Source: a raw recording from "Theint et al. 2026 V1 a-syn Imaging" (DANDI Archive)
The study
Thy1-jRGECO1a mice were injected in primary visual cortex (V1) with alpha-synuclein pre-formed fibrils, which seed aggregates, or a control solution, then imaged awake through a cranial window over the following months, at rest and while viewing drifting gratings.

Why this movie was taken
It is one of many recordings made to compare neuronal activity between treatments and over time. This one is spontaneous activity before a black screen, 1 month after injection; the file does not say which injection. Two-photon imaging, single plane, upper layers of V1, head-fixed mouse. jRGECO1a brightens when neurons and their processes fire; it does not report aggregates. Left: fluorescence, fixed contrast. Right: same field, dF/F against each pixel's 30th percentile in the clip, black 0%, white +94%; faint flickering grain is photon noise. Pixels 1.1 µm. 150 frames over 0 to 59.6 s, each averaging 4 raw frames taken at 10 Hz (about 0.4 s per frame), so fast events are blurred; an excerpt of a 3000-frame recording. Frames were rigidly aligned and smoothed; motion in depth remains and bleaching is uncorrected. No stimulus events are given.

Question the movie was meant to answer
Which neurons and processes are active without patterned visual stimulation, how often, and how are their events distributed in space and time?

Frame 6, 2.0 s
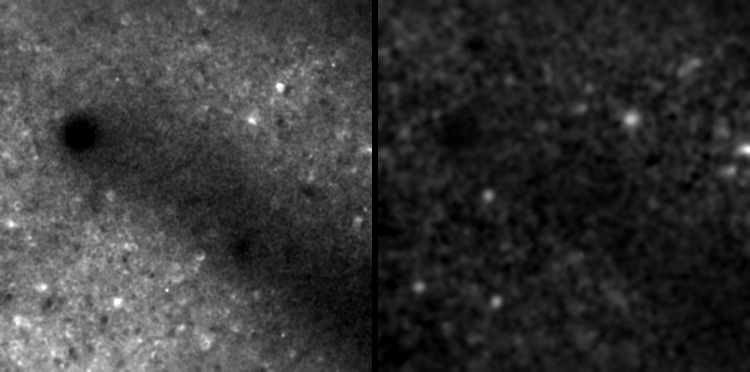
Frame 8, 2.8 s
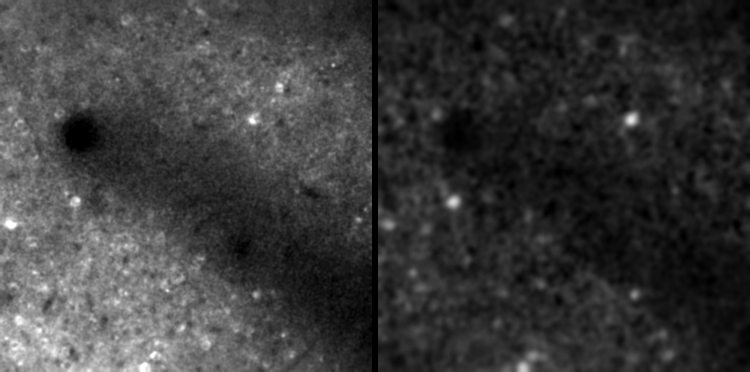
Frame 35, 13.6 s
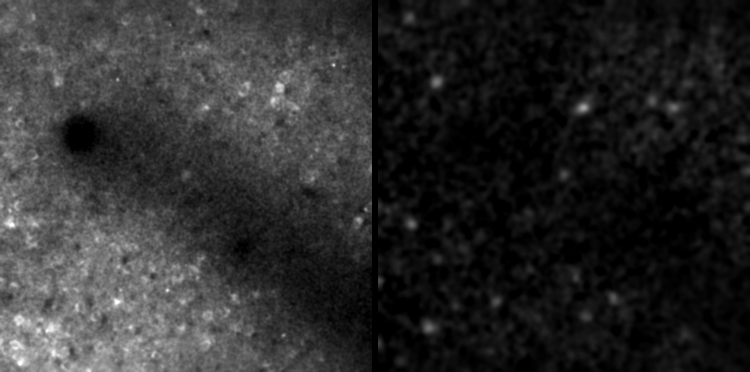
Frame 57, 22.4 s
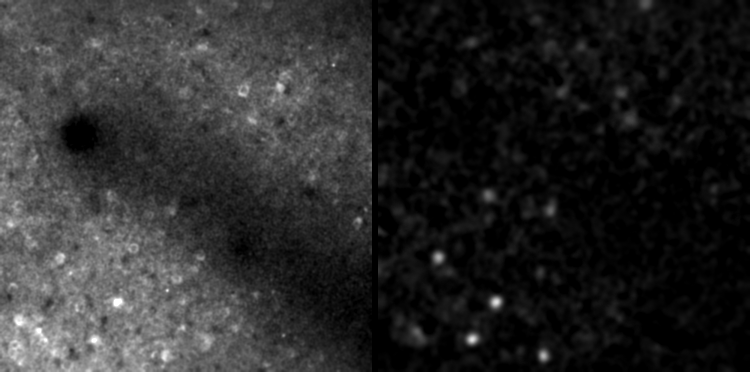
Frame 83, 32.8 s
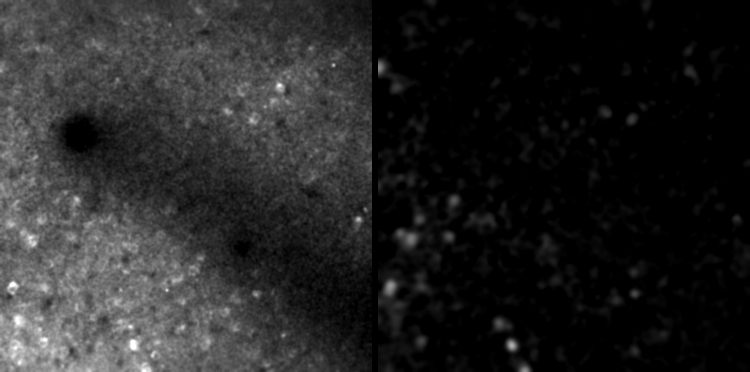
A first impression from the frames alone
The margin neuron fires in neuropil lulls and appears to sit at or below its own baseline when the neuropil is high. The notes record that this cell's strong bursts (10.0, 18.4, 28.8, 45.6 s) mostly fall when the neuropil is low. The close-ups add the opposite half. At 3.2, 25.2 and 32.0 s, and probably 4.8 s, the surrounding neuropil is raised and this cell's place looks like a small dark spot in dF/F. Black is clipped at the baseline, so the depth of any fall is unknown. One reading is a neuron suppressed by the state that drives its neighbours, for example through inhibition linked to arousal or running; that is inference. The main alternative is depth motion. The plane moves at about 30.4 to 32.4 s, and at 32.0 s a different spot glows just below the cell's usual place, so the cell may simply leave focus. Either answer matters: it is an anti-phase neuron, or neuropil rises travel with plane shifts that bias dF/F.

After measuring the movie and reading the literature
Silent neuron looks dark when surroundings brighten
One very active mouse visual cortex neuron appears as a dark hole in 8 to 12 of 150 frames because it is silent while the tissue around it brightens; its resting fluorescence shows no measurable fall, and its apparent preference for firing in quiet moments is weak and unproven in one minute.

A neuron that falls quiet whenever the tissue around it becomes active would be interesting: it might be held down by inhibition tied to arousal. The soma beside the vessel shadow looks like one. It flares in calm moments and appears as a dark hole in dF/F at 3.2, 4.8, 25.2 and 32.0 s.

Against that reading first: its raw trace is not significantly related to neuropil (rho -0.08, p 0.29), nor in either half of the clip. Running and pupil, which the mechanism needs, are not available.

The holes are real in the display: 4 of 4 named frames, and 8 to 12 of 150 depending on whether a neighbouring cell is masked. They do not show suppression. The resting floor is 270, 260 and 268 units in high, middle and low neuropil. An injected fall of 7% per neuropil SD was detected; 4% was not, so a small fall is not excluded.

My first account, that frequent firing raises the baseline, failed. With a 10th-percentile baseline the soma reads near or above zero but stays 10 to 20 points below its ring, and dark frames barely drop, from 14 to 12. What suffices is contrast: a synthetic cell with a steady floor and bursts that ignore neuropil gives about 12 to 19 dark frames, where 14 are observed in the same pipeline. Silent cells darker than their ring in high neuropil are 184 of 184 here, though this one is the most extreme. Cells with 8 or more dark frames number 37 of 200 active cells in five other movies, present in all five.

Image shifts contribute. Six of eight dark frames lie in the top quarter of the leading texture component, and the silent soma dims about 2% per SD of it. That it is depth is inference. The spot glowing below at 32 s is a separate neuron.

The burst half is weak. Significance (p 0.04) appears only after subtracting the whole ring, which follows neuropil, a step known to create negative signals (see also). Peak tests give p 0.02 to 0.11. Two texture controls leave it near -0.10 or +0.06. On the other side, removing frames high on the leading component gives -0.255, regressing it and time gives -0.235, and this cell has the lowest neuropil rank at its peaks of 40. No cell of 200 elsewhere is as negative in its raw trace. It is unusually weakly coupled in this minute, and unproven as anti-phase.

The source paper could not be read. V1 pyramidal cells of either running sign are known.

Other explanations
1. Neuron suppressed below its resting level by the state that drives neighbours: about 6%. FOR: most negative contrast of 184 cells and low quiet slope. AGAINST: flat floor; 7% of floor per SD would have been seen, but 4% would not; a synthetic unsuppressed cell gives as many dark frames.
2. Neuron whose bursts avoid high neuropil: about 12%. FOR: ring-subtracted rho -0.177, p 0.044, and -0.255 on the 112 frames without strong texture shift; -0.235 with the leading texture component and time regressed out; lowest peak rank of 40 active cells, 26 of them significantly high; same sign in both halves. AGAINST: raw soma p 0.29, and p 0.35 on those 112 frames; the ring follows neuropil at 0.82, so full subtraction pushes any cell negative; on the 89 frames passing two texture-correlation cuts -0.104; partial +0.06 with five texture components, texture correlations and time, which may over-control; ring-subtracted p 0.32 and 0.20 in the halves; cell picked after viewing. In this movie 15 of 269 cells are significantly negative and 41 positive, so negative cells are few but not unique.
3. Cell leaves focus and reappears below: about 4% as the whole cause. FOR: frame 81 has the lowest global texture correlation (0.74). AGAINST: the spot below is a separate cell 15 px away, its own trace (rho with target -0.02), visible as its own ring in quiet frames; target shape r 0.95 and 0.90; in-plane shift <0.5 px.
4. Noise: unlikely for the dark spots, possible for burst timing.

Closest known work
Nearest: PMC5946730 (opened, passages): mouse V1 two-photon; 35% of identified pyramidal cells correlate significantly, positively or negatively, with running; uncorrected out-of-focus fluorescence can create an artifactual negative correlation with running; neuropil factor set from the 5th-percentile lower envelope, the logic used here. Differs: running was measured and neuropil coupling was not the subject. Left as new: nothing established; only that 1 active cell of 40 here has this weak coupling.
PMC5823956 (opened, passages): neuropil subtraction can yield negative signals and negative transients. Same artefact class as soma minus ring; GCaMP data, no dark spots in a percentile dF/F movie in the passages read.
PMC7318612 (opened, passages): z-motion alters apparent activity-running correlation in mouse V1; concerns boutons, larger structures being less affected.
PMC8643497 (opened, passages): awake S1 imaging after striatal fibrils; more spontaneous activity, more whisking-associated correlation; no anti-phase cell in passages read.
PMC8853659 (opened, passages): human MEG and pupil; not close.
PMC13171287 (abstract only): soloists and choristers in macaque V1/V4, the nearest named category.

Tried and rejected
REJECTED: (a) my first explanation, a burst-raised 30th-percentile baseline, failed as the cause of the holes and is withdrawn; (b) ring-subtracted peak test at one threshold, since the ring enters peak selection; (c) silence defined by the ring-subtracted signal, circular (a check failed with a syntax error; rerun as a check with raw-soma silence); (d) ROI 2 px off centre in a check, redone; (e) the 'displaced cell' at 32 s.
COULD PROCESSING HAVE PRODUCED IT? Hole: yes in part. Per-pixel dF/F turns a uniform neuropil rise around an unchanged soma into a hole, and clipping at zero hides its depth; the synthetic cell shows this suffices. Burst timing: the 60 s excerpt gives few bursts, 4-frame averaging blurs fast events, and the left panel saturates in 18 frames, which clips bursts but changes ranks little (inference). Rigid alignment leaves depth motion. The single plane cannot separate depth from activity.
NOT RUN: full recording, running, pupil, z-stack; none supplied.

